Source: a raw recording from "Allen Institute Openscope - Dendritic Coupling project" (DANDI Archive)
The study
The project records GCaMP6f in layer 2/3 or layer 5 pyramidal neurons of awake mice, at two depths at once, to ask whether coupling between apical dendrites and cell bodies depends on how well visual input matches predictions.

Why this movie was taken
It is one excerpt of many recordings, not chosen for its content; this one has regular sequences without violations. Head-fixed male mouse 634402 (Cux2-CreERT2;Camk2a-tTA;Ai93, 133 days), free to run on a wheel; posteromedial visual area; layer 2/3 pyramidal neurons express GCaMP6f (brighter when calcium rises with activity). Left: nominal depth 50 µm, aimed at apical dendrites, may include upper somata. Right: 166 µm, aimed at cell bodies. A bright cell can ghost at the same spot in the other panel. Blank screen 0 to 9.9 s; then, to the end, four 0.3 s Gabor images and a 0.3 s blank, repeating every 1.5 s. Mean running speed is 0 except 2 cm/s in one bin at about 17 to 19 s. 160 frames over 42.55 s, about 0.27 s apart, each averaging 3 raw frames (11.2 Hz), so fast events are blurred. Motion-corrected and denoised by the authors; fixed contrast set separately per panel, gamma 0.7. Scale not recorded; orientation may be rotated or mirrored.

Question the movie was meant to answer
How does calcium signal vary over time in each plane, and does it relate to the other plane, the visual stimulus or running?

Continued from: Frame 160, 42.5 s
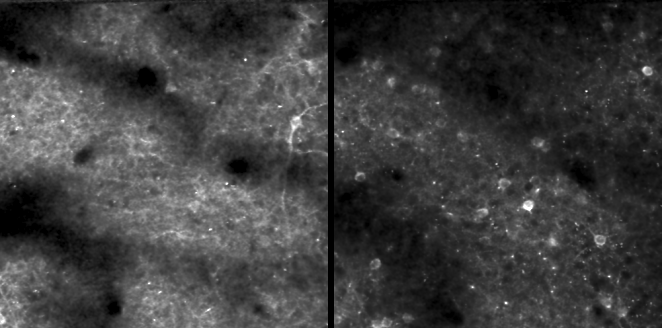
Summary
Layer 2/3 pyramidal neurons integrate synaptic input and fire brief spike bursts. Each burst admits calcium that GCaMP6f reports until it is cleared, within a few tenths of a second to about two seconds. In this movie activity stays sparse: a few deep somata are active repeatedly while most neighbours remain resting rings. Bursts occur during the blank screen (0.5, 3.2, 6.2, 7.8 s) and continue after images begin at 9.9 s. The central soma bursts strongly at 9.9 and 12.6 s, when its proximal dendrites also brighten, and repeatedly until 42.5 s. The marginal soma, first active at 3.7 s, saturates around 21 to 23 s and again near 32.1 s, and the two cells often rise together. A compact central cell flares at 6.2 and 36.9 s. In the shallow plane the neuropil stays nearly constant, but small dendritic groups activate at 11.0 to 11.2, 13.1 to 13.4 and 21.1 to 21.4 s, and a lower arbor is active repeatedly from about 14 to 23 s.

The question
The movie answers this partly. Calcium variation is clear in both planes: somatic bursts below (12.6, 23.3 s) and rarer, local dendritic events above (13.4, 21.1 s). Coupling between planes is only suggested. Shallow branches lit with the marginal soma at 13.4 and 21.1 s, but not with its many other bursts (24.6, 32.1 s), and once at 11.0 s as it was fading; no connection is visible. Many other matches are probably ghosts, as at 12.6 and 21.9 s. No consistent visual locking appears: the burst nearest the first image was already rising in the blank, and later ones fall at varied cycle phases, although weak responses would need trial averaging. Running was too brief to judge; the lower arbor's activity began before it, though it peaked during it.

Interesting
The central and marginal somata rose together, within about a frame, near 9.6, 13.4, 20.9, 23.0, 24.4, 27.3 and 31.0 s, more often than when one trace is shifted in time against the other. Yet they also fired apart (12.6, 35.9 s) or in sequence (3.2 then 3.7 s, 38.0 then 38.5 s). They may share input that each converts differently into spikes. Confidence is fairly good that they co-activate, low on cause. Longer recordings, then paired patch recordings, would test this.

The marginal soma's candidate tuft branches joined two of its bursts but not others of similar brightness. In layer 5, tuft events almost always appear in the soma while many somatic events fade toward the tuft (PMC6974354), and in some layer 2/3 branches back-propagating spikes fail to evoke calcium entry (PMC8979587). Such branch failure could explain the mismatch, or the branches may belong to another cell. Confidence is low, because parentage is unproven and saturation hides burst size. Single-cell labelling with fast imaging at both depths would test it.

The lower shallow arbor stayed active for over a second, repeatedly, without a visible deep soma. This could be local dendritic spiking or an out-of-view neuron's firing. Confidence is good in the event, low in its origin. Volumetric tracing to the soma with simultaneous somatic recording would decide.

